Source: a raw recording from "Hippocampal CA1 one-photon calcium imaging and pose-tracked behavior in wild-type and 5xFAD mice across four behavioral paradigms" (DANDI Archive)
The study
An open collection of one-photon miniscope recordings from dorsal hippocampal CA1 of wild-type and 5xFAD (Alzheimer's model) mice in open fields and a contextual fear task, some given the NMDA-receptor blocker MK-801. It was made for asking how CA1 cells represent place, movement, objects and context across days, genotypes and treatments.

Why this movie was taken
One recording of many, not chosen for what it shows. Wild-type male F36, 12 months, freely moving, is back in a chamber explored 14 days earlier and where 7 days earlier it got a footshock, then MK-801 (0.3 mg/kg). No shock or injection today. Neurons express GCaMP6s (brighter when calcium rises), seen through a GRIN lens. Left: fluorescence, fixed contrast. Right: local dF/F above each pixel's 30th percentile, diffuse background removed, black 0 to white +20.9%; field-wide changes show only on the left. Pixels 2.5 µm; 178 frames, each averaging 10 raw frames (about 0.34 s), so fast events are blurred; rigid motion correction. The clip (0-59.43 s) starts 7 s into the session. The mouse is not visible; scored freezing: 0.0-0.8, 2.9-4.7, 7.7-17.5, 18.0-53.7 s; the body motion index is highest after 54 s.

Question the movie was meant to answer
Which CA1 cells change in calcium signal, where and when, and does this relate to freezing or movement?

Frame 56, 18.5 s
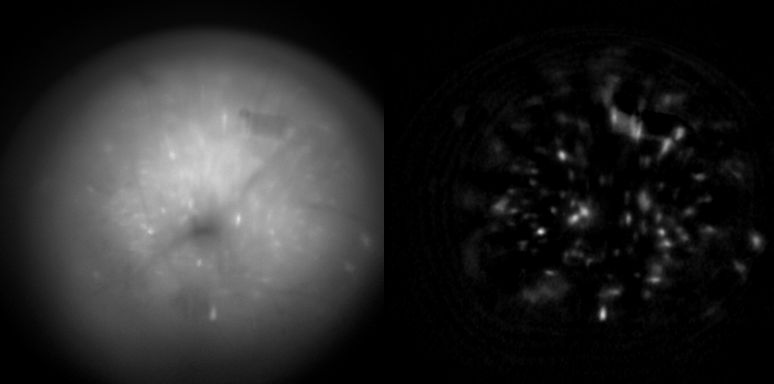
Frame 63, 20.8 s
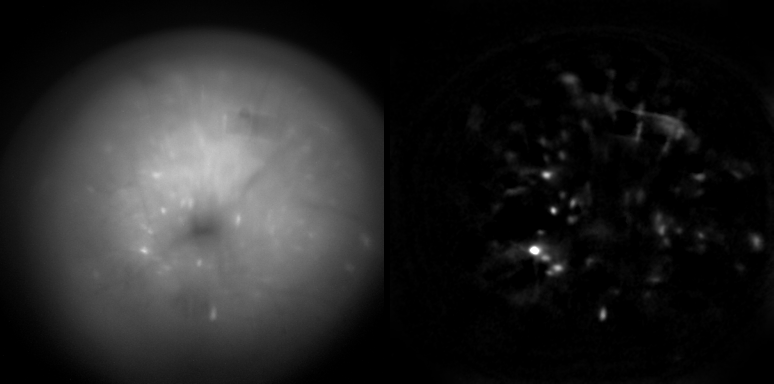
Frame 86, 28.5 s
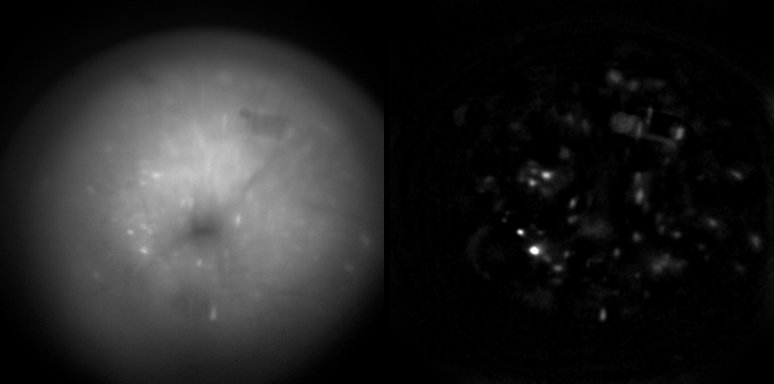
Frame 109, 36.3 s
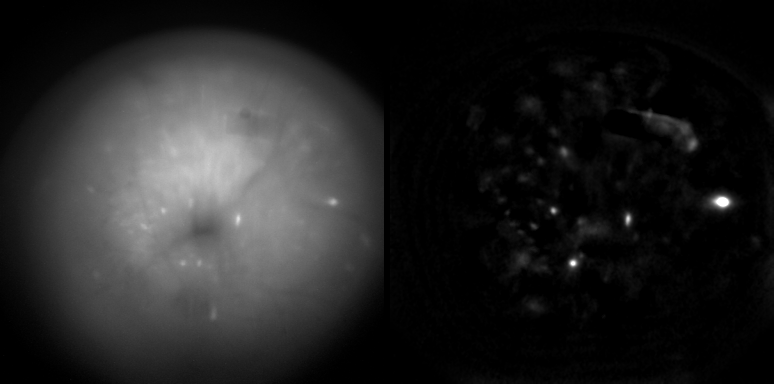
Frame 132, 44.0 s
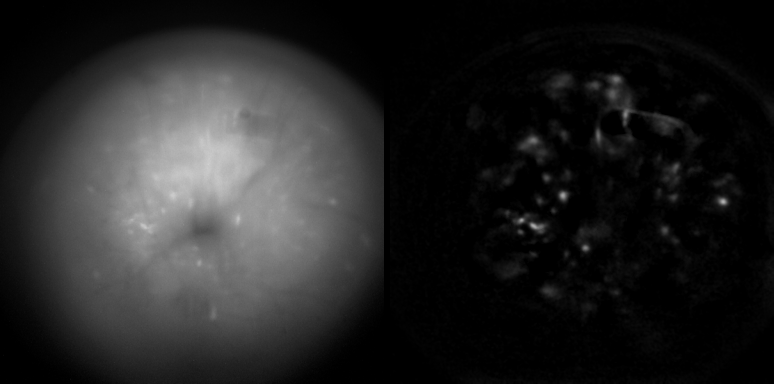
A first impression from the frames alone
One cell stays lit through most of the long freeze and is not evident once movement resumes. Seen: a soma at one fixed position is lit in nearly every sampled frame from about 18.8 to 49.0 s, modest but steady while its neighbours turn over. It is weak or hard to make out around 25-29 s. It is not evident in the sampled frames of the earlier freezes, at 50.7-52.4 s, or during vigorous movement, when most of the field brightens. The notes follow it only to about 24 s. Established: some hippocampal cells, described best in CA2, signal current position during immobility. Inference: it may fire tonically for the place where the mouse froze, or with sustained immobility. Its absence in the third freeze argues against a general freezing cell and suits a location or context signal, or a slow state.

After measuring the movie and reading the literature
A long-lit cell, not shown tied to freezing
One hippocampal cell was bright in three blocks during a mouse's single long freeze, but when all 230 detected cells are allowed for, that overlap is no more than chance would give, and similar long-lit cells occur in other recordings.

First, what fails. The claim that this cell signals sustained freezing or the place of freezing needs several long freezes, the mouse's position, and a test that allows for picking one cell among many. The first two are not available: the clip holds one long freeze and no position. The third I ran, and it came out against the claim. The freezing difference, largest of 230 detected peaks, is matched by the best of 230 cells under joint circular shifts (p=0.27) or phase randomisation (p=0.38). The motion correlation, rho -0.71 and also the most extreme, gives p=0.59. In the first 18 s, without the long freeze, the cell is 0.20 in freezes and 0.17 outside, rank 89 of 230. With one long freeze these tests have little power, so a link is unsupported rather than disproved.

What is seen is a real soma. It is the one compact spot bright in the 20th-percentile image of the long freeze, with stable position and size in 12 of 12 sampled on-periods. The unprocessed left panel shows the same rises and falls, and the plateaus and gap survive 8 of 8 background settings. Percentile baselining, background removal and 10-frame averaging therefore did not create it, although averaging merges separate fast events into plateaus and the one-minute excerpt leaves a single long freeze. Its level in movement depends on the background weight, and an axial focus change then is not excluded.

The description needs narrowing. The cell was on in three blocks, 18.5-25.9, 29.9-43.6 and 45.3-49.0 s. It was near baseline at 27-29 s while the mouse was frozen, and off by about 49 s with freezing scored to 53.7 s, although motion rose slightly from 50 s. It also brightened weakly at 4.4-5.0 and 13.4-14.8 s, so "absent in the third freeze" does not hold.

Such activity is ordinary in these recordings. Runs of 13 s or more beginning inside the clip occur in 9 of 227 strong cells in 4 of 5 other movies, and two separate runs of 6 s or more in 7 of 227, including 2 of 138 in the same mouse's open field.

My reading (inference, about 60%) is a CA1 neuron with slow or repeated activity that happened to overlap one freeze. A stillness-preferring cell (17%) and a stationary place cell (10%) remain open; cause, spiking and cell type are untested.

The record reports no such result and I found no paper on the dataset. The nearest paper opened, PMC13400744, already shows CA1 location coding in immobility; nothing new is established here. The full session with position would decide.

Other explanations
1. Cell preferring long or deep immobility, about 17%. For: top of 230 on two measures. Against: corrected p 0.27-0.59; no difference in the first 18 s; rank 31 of 230 for motion within 8-54 s; gap at 27-29 s while frozen.
2. Signal for the place where the mouse froze, about 10%. For: CA1 keeps some location code in immobility. Against: position unavailable, so untested; signal near baseline at 27-29 s and from about 50 s while freezing is still scored.
3. Immobility-active interneuron, about 6%. For: CAG promoter does not exclude interneurons; local contrast falls when the surround rises (detrended r -0.54, rank 7 of 230). Against: the raw disc does not (r +0.15), so subtraction could make it.
4. Focus, background or baseline artefact, about 4%. For: level in movement depends on background weight; axial focus shift in vigorous movement is not excluded. Against: stable centroid and size, independent neighbours, raw-disc rise and fall.
5. Slow indicator or unhealthy cell, about 3%. Against: falls from 19 to 6 units in about 3 s.

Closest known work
Nearest opened: PMC13400744. CA1 place cells in head-fixed mice stay location-tuned in immobility, at lower rates than in running and more in active than quiet immobility. Same: CA1 firing while still. Differs: electrophysiology, known position, no fear. Left as new: nothing established, only one cell's time course in one long freeze.
PMC6608968 (opened): CA1 calcium 'trace cells', 40 of 80, activity correlated with freezing. Differs: tone trace conditioning, cue-locked.
PMC6428725 (opened): CA1 oriens/alveus interneuron calcium in locomotion and immobility. Differs: no fear or freezing, head-fixed.
PMC11501041 (opened in part): interneurons promote CA1 synchrony in immobility; no freezing.
PMC12405281 (opened in part): miniscope in 5xFAD and wild type in fear conditioning, network measures in the passages read.
PMC12173461 (opened in part): head-fixed contextual fear with CA1 imaging; immobile frames removed for place fields.
PMC12714023, PMC10062487 (not opened, abstracts): persistent CA1 firing in slices, up to tens of seconds in the first.
The CA2 immobility paper could not be opened and is only a remembered lead.

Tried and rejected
Freezing or motion link after allowing for 230 cells: not supported, p=0.27, 0.38, 0.59. Earlier freezes alone: no link, rank 89 of 230. My first draft's statements that long runs recur in 5 of 5 movies and that the cell switches off 5 s before movement are withdrawn: many of those runs were drift or signal already on at the start, and motion rises slightly from 50 s. Lateral drift and right-panel display artefact: rejected. Suppression by population activity: not in the raw disc. Same cell in the open-field movie: not identified; landmark fit has up to 3.1 px error and the nearest cells are 6-8 px away. Freeze-linked cells in other movies at uncorrected p<.05: 5 of 55, 2 of 56, and 23 of 142 (F41, weak, correlated traces, not pursued). Tests that cannot be run here: full session, position, several long freezes, cell type.

